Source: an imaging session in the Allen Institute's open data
# Inhibition in the visual cortex of a mouse that ran instead of working

This mouse was meant to lick for water whenever a picture changed. She did so for 1 of 346 changes. Instead she ran, covering almost a kilometre in 75 minutes, while 595 inhibitory neurons were recorded in her primary visual cortex. The session therefore shows cortical inhibition in an animal that is highly active but earns almost nothing from what she sees.

Three things stand out. Between seven and nine in ten interneurons quieted within about a second of her standing completely still, yet the population fell far less if she stopped advancing and kept fidgeting. Within the moving state, cells that favour pictures traded activity with shallower cells that favour a blank screen. And over the hour the response to the pictures halved, then all but vanished in the last six minutes, for reasons that could lie in the eye as well as the brain.

## The circuit and the experiment

Cortical interneurons release the inhibitory transmitter GABA and fall into a few families. Parvalbumin cells restrain the cell bodies of excitatory neurons, and somatostatin cells restrain their dendrites. VIP cells mainly inhibit somatostatin cells, which inhibit them in return. Layer 1, at the surface, holds further types, including neurogliaform cells, which spread slow inhibition over nearby dendrites. Here all these families carried the same calcium indicator, jGCaMP8s. They were seen together but cannot be told apart, so every family name attached to a recorded cell below is a guess.

The cells lay in a column 400 µm wide, sampled at eight depths from 40 to 320 µm, about 9.5 times a second. That spans layer 1 and layers 2/3. Activity is given as percentage change in fluorescence (ΔF/F), and differences as percentage points. Light from the surrounding mesh of axons and dendrites, the neuropil, leaks into each cell's signal. Where this matters, a second, "strict" count has all of that surrounding signal taken away.

The mouse, a five-month-old female, was head-fixed on a disc. One of eight natural pictures flashed for 250 ms every 750 ms, repeating until another replaced it. On 185 occasions a flash was skipped. Five minutes of grey screen came before and after this hour, and ten showings of a 30-second film ended the session. By the protocol, this was a repeat session with the second of two picture sets. She received six rewards, five of them free and all in the first two minutes. Only 47 licks were registered, few even after water arrived, so she may have had little thirst or the sensor may have missed licks. She exceeded 5 cm/s for 92% of the session.

## Stillness turns most interneurons down

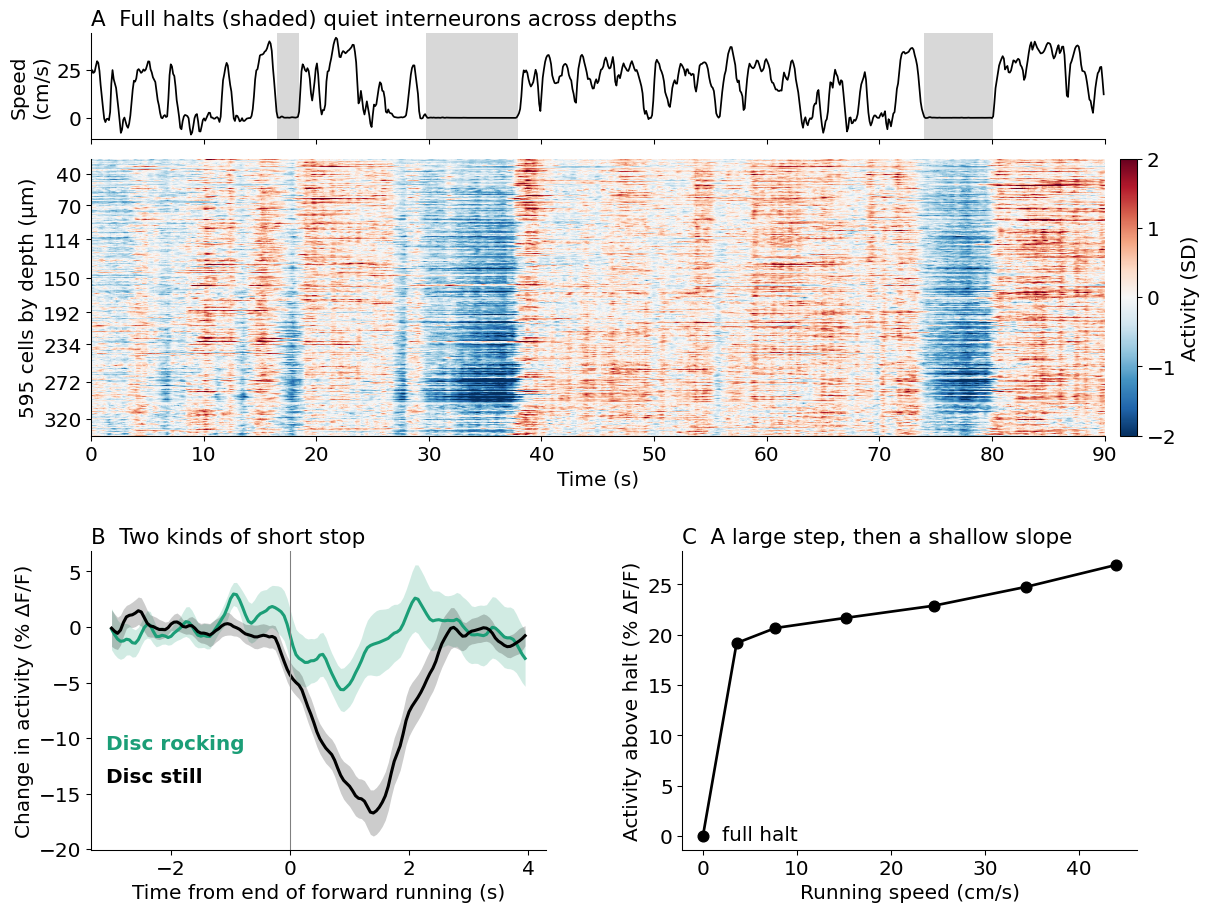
The disc came fully to rest for 1.5 seconds or more only 26 times, for 80 seconds in all, and never before minute 24 of the task. About a second into these halts, the average interneuron had lost 18 points of activity. For scale, the average response to a repeated picture was 3.3 points. With all surrounding signal removed, the two figures were 12 and 1.6. The fall was reliable in 541 cells (91%), and no cell reliably rose. On the strict count 431 (72%) fell and a handful rose. The population dropped in 25 of the 26 halts.

Loss of forward speed does not explain this. Sometimes the mouse stopped advancing but went on rocking the disc back and forth. Among stops shorter than three seconds, 18 with a still disc lowered activity by 16 points. The 15 with a rocking disc, which were slightly briefer, lowered it by only 3 on average (panel B). Speed itself added little. In the half-hour that held most halts, activity stood 19 points above halt level during brief moments at 2–5 cm/s, and gained only 8 more by 44 cm/s (panel C). Over the whole session that further gain was about 3.

The cells came back quickly, recovering halfway about 0.15 seconds after the disc began to turn. Shallow and deep cells returned together, and a lead over the first movement could not be established.

A brain that shifts as the animal stops could mimic such a signal, but it should move some cells into focus and others out. The fall had the same sign almost everywhere. It was also similar in cells that brightened and cells that dimmed as the focus slowly drifted (19 and 17 points).

The likely cause is a shared input that follows movement or the arousal that comes with it, which cannot be separated here. In other work, acetylcholine-releasing axons in visual cortex carry a nearly binary locomotion signal (Yogesh and Keller, 2024, eLife), which would fit the step seen here. Falling excitation from neighbouring neurons could contribute too. Every halt came during the pictures or the film, and under visual stimulation running is known to raise VIP, somatostatin and parvalbumin activity alike (Pakan and colleagues, 2016, eLife). Some interneuron types, however, are most active in a resting, synchronised cortex (Bugeon and colleagues, 2022, Nature). Perhaps halts of at most eight seconds never let this cortex reach that state.

## Two sets of cells take turns

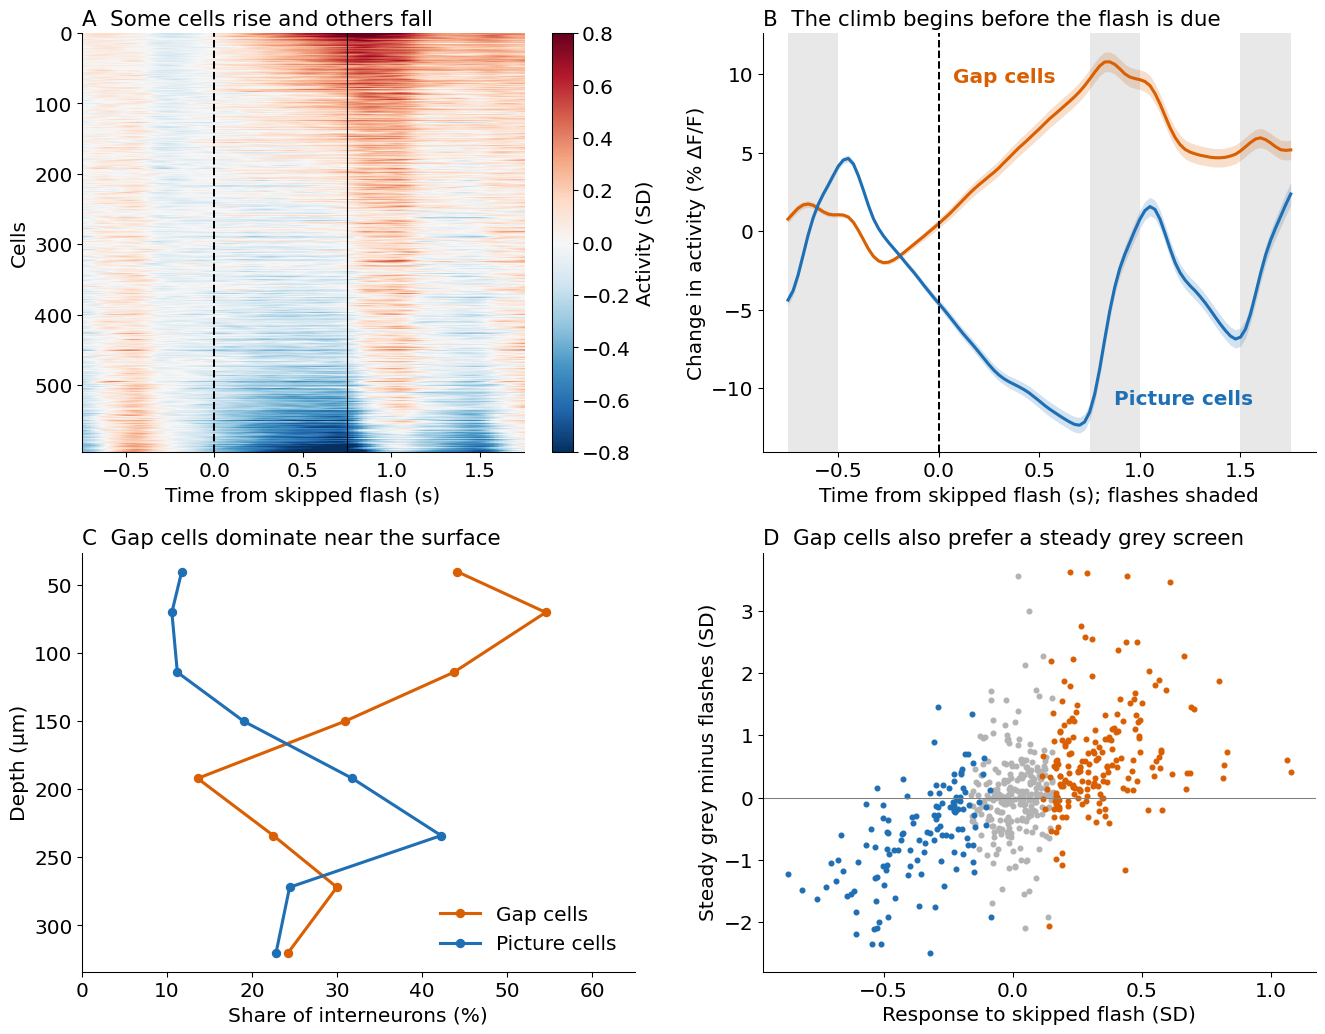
When a flash was skipped, 196 cells (33%) climbed through the blank; call them gap cells. Another 129 (22%) sank without the flash; call them picture cells. The strict counts were 182 and 145. These are the two ends of a continuum, but each cell held its place on it: responses in two separate halves of the skipped flashes correlated at 0.95.

The mix changed with depth. At 40–114 µm, 47% of interneurons were gap cells and 11% were picture cells. At 192–234 µm the shares were 18% and 37%. Deeper still they were about even, at 28% and 24%. A blank moment thus favours the interneurons of layer 1 and upper layer 2, and a picture favours those in the middle of layers 2/3.

Picture cells carried more visual detail. Of them, 77% distinguished among the eight pictures, against 46% of gap cells. They also followed the film more faithfully, with a typical correlation between showings of 0.47 against 0.24.

The two sets alternated within the ordinary flash cycle. Gap cells peaked about 50 ms after a picture appeared and then declined, just as picture cells began to rise. Picture cells peaked at about 310 ms. Gap cells reached their low at about 500 ms and started climbing again.

The responders also had an order among themselves. Among the 145 most reliably driven cells, the median time to half of the peak response was 105 ms. The fastest tenth took under 50 ms and the slowest tenth over 200 ms. That order repeated across separate trials (correlation 0.92). It followed depth only weakly, with shallow cells tending to be slower once the surrounding signal was removed. It probably reflects mainly differences in cell type, input and calcium handling.

VIP cells are known to ramp up between familiar pictures and through skipped ones (Garrett and colleagues, 2020, eLife). VIP and somatostatin cells also prefer weak and strong contrast respectively (Millman and colleagues, 2020, eLife). A fair guess is that gap cells include VIP cells and layer 1 types, while picture cells are largely somatostatin and parvalbumin cells that suppress them. The two sets are not a simple seesaw, however. Their flash-to-flash fluctuations were positively correlated (0.25), and both fell at halts. The screen pushes them apart while the animal's state moves them together.

## The climb looks more like release than surprise

Gap cells gained about 9 points across a skipped flash, and as a group they rose on 92% of such occasions. They did so whether the mouse was speeding up or slowing down (9.7 and 8.1 points). The climb evidently needs no current supply of reward, although earlier training may have shaped it.

It is tempting to read the climb as a signal that an expected picture failed to arrive. Two observations argue for something simpler. First, the climb was under way about 250 ms before the flash was due, when nothing unexpected had yet happened. It passed that moment with no reliable change of slope, at 10–12 points per second. Second, the same cells favoured a plain grey screen before any picture had been shown that day. In the two minutes before the task, 82% of gap cells were more active than in the two minutes after it began, against 20% of picture cells. Across all cells, this preference for steady grey predicted the response to a skipped flash (rank correlation 0.58; panel D).

Probably movement keeps gap cells excited, each picture knocks them down, and a skipped flash gives them longer to recover. Learned anticipation of the next flash would also begin early and may contribute, but it would not by itself explain the preference for steady grey.

## The cells registered changes that the mouse did not report

A changed picture evoked 1.6 times the response of a repeated one, 5.2 points against 3.3. The extra response was reliable in 200 cells (105 on the strict count) and was gone by the second flash. It was commonest at the top and bottom of the column, appearing in 60% of cells at 40 µm, 14% at 234 µm and 41% at 320 µm. The strict count kept this shape, at 26%, 8% and 29%.

On trials held out for testing, the interneurons' joint response identified which of the eight pictures had just appeared 89% of the time. It distinguished a change from the preceding repeat 81% of the time, where chance is 50%. The information even reached her legs. She briefly slowed by 1.9 cm/s after a change, against 0.2 cm/s after a repeat. That slowing did not create the neural signal, since changes still evoked 1.4 times the usual response when she did not slow.

The lack of licks was therefore not a failure of this cortex to register the pictures. Adaptation is the simplest source of the change signal: repetition weakens the inputs serving one picture, and a new picture arrives through rested ones.

## Over the hour, the pictures lost their hold

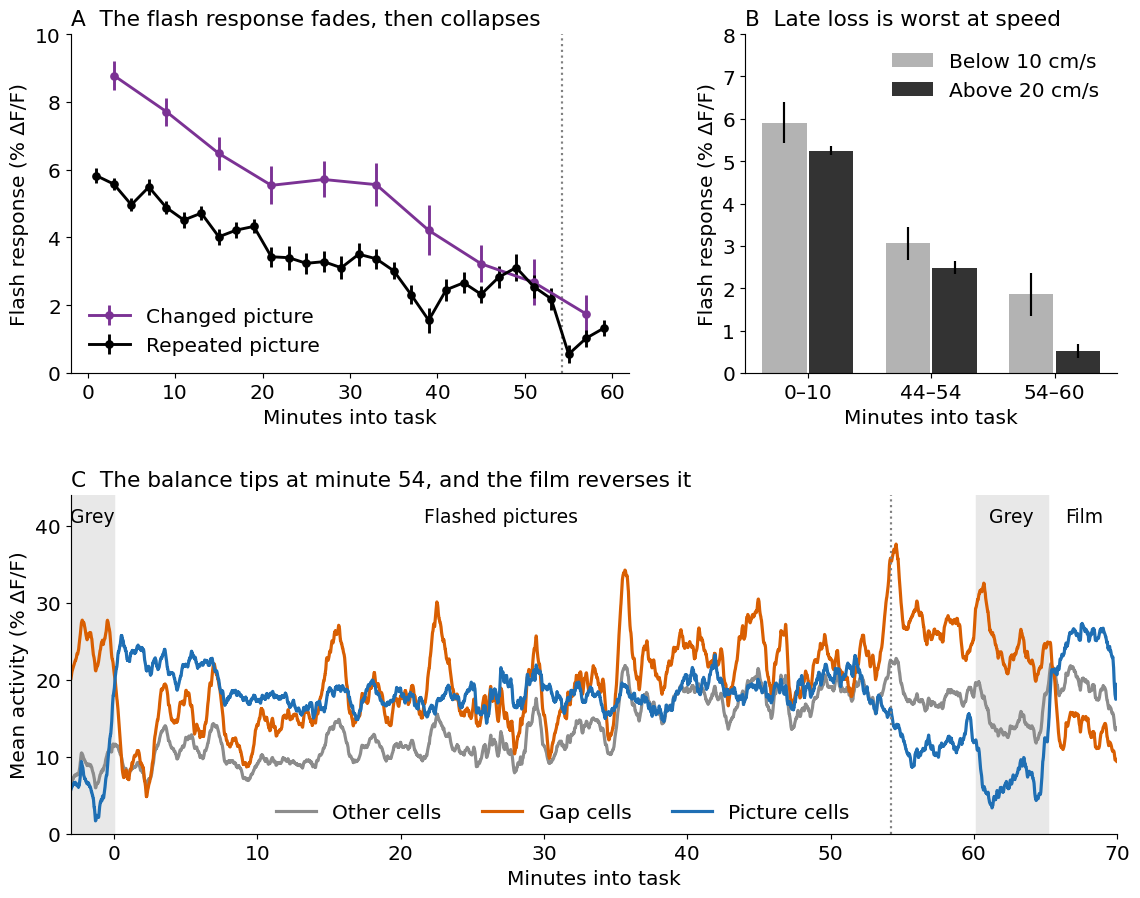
The average response to a repeated picture halved, from 5.2 points in the first ten minutes to 2.6 in minutes 44–54. The response to changes fell further, from 8.4 to 2.9, so a change ended up evoking hardly more than a repeat. The decline affected all eight pictures and all eight depths. It was at least as strong in the neuropil, which pools many inhibitory axons and dendrites.

Running speed was the same in the two periods, at 22 and 23 cm/s, and the cells had not bleached. The focus did drift, by 8–12 µm over the session. But cells that brightened, dimmed or held steady all kept about half of their response. Nor had the cells stopped signalling, since late halts lowered activity as much as those in mid-session (20 against 17 points).

Sustained activity did not follow this decline. Picture cells stayed near 19%, far above their grey-screen level of 6%. Gap cells crept up from about 14% to 23%, but cells in neither set rose almost as much, from 10% to 18% (panel C). That creep was therefore not a specific release of gap cells, and drifting focus may account for it.

Then, near minute 54 and around a few stray licks, the flash response collapsed. It averaged 0.9 points for the rest of the task. Now the balance did tip. Picture cells sank from 19% to 12% activity and gap cells rose to 28%, while the other cells held steady. The climb during skipped flashes shrank to under 2 points. In this last stretch the response depended on pace: 1.9 points in the few moments when she moved slowly, and about 0.5 when she ran fast (panel B). At the start of the hour, pace had made little difference.

The film reversed the balance. Picture cells rose to 25% and gap cells fell to 15% (panel C). Of the 129 picture cells, 126 followed the film reliably, even allowing for running. The circuit could still be driven by vision.

Habituation to unrewarded pictures is a plausible cause of the slow decline. In other work, parvalbumin cells disengage as a stimulus becomes familiar over days, although somatostatin cells do the opposite (Hayden and colleagues, 2021, Journal of Neuroscience). The sudden, pace-dependent collapse looks less like habituation. A narrowed eyelid or a shifted gaze during running would explain it, and could have contributed to the slow decline as well. No eye measurements were available. The session shows that visual drive to these cells weakened, but not where between eye and cortex it was lost.

## Cells that went their own way

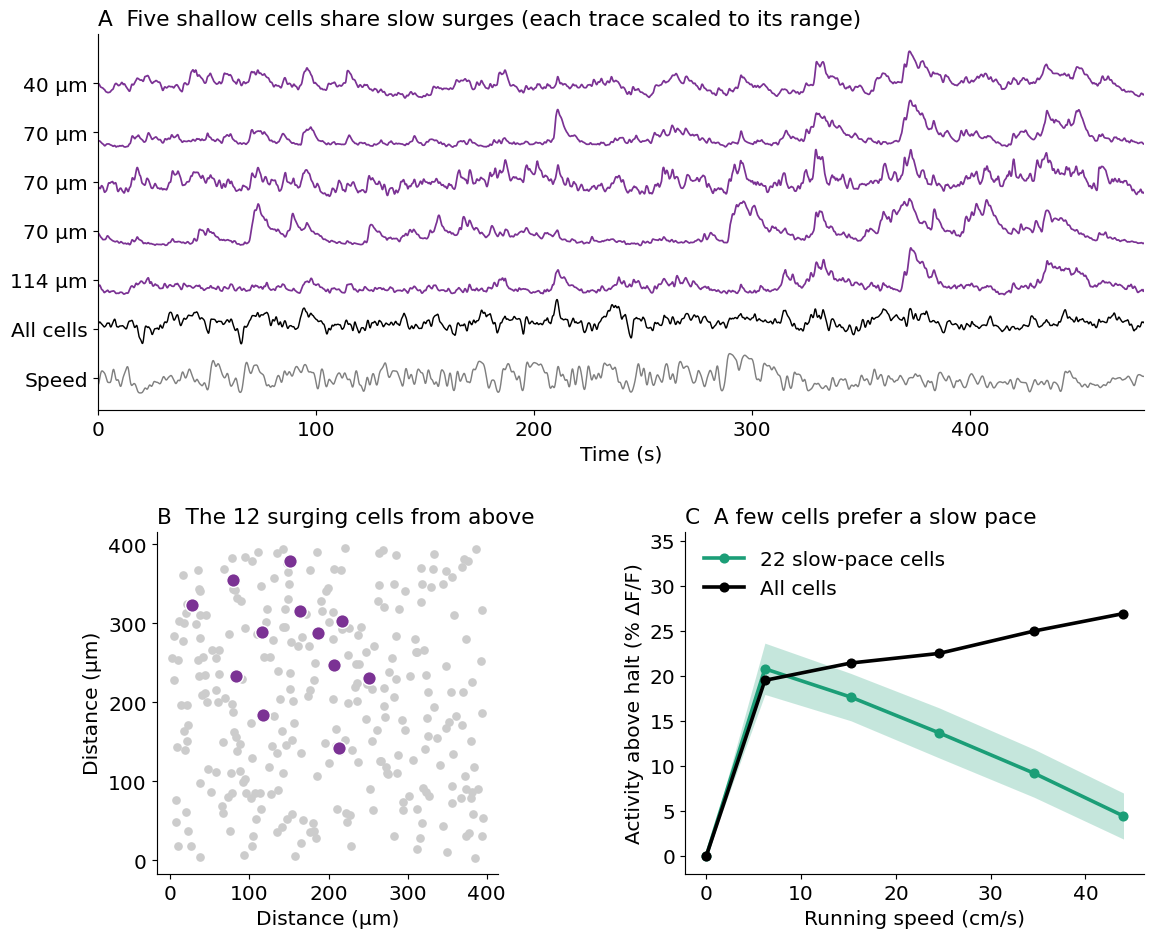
Twelve cells at 40–150 µm, seven of them at 70 µm, shared large, slow surges. There were 67 in the hour, typically 7 seconds long and about 50 points high. With running and population-wide activity set aside, the members still correlated at 0.37 in the second half-hour, when typical pairs were near zero. They formed a loose patch, lying on average 126 µm apart across the cortical surface, against 204 µm for random shallow cells.

The surges hardly tracked speed, and followed changes or skipped flashes no more often than chance. The group was nevertheless more active during the flashes than on grey (24% against 9%). One guess is a cluster of electrically coupled cells in and just below layer 1, sharing an input from elsewhere in the brain. Another is that shifts of gaze occasionally bring an effective feature into the part of the scene they share.

Twenty-two cells (4%), spread over all eight depths, preferred a slow pace (panel C). Their activity declined with speed in both halves of the task, whereas 107 cells rose with speed by the same standard. At 2–10 cm/s the slow-pace cells stood 21 points above their halt level, much like other interneurons. Beyond 40 cm/s only 4 points remained, against 27 in the population. They may receive the common movement signal together with inhibition that grows with speed.

Very few cells ignored the screen altogether. Even on the strict count, only 27 (5%) showed no response to flashes, picture identity, changes, skipped flashes or the film. They were scattered through all depths and were typically less than 10% brighter than their surroundings, against 38% for the other cells. Most are probably too faint to read, and they give little evidence for a separate non-visual class.

## What this session suggests

In this one mouse, movement or its accompanying arousal set how active the interneurons were as a whole, and the screen set which of them were most active. Pictures favoured cells in the middle of layers 2/3, and blankness favoured cells near the surface. The same opposition appeared within a single flash cycle, across minutes of grey screen, and when visual drive collapsed at the end of the hour. If gap cells include many VIP cells, their rise should release excitatory dendrites from inhibition whenever a moving animal has little to see. Excitatory neurons were not recorded, so that last step remains a prediction.

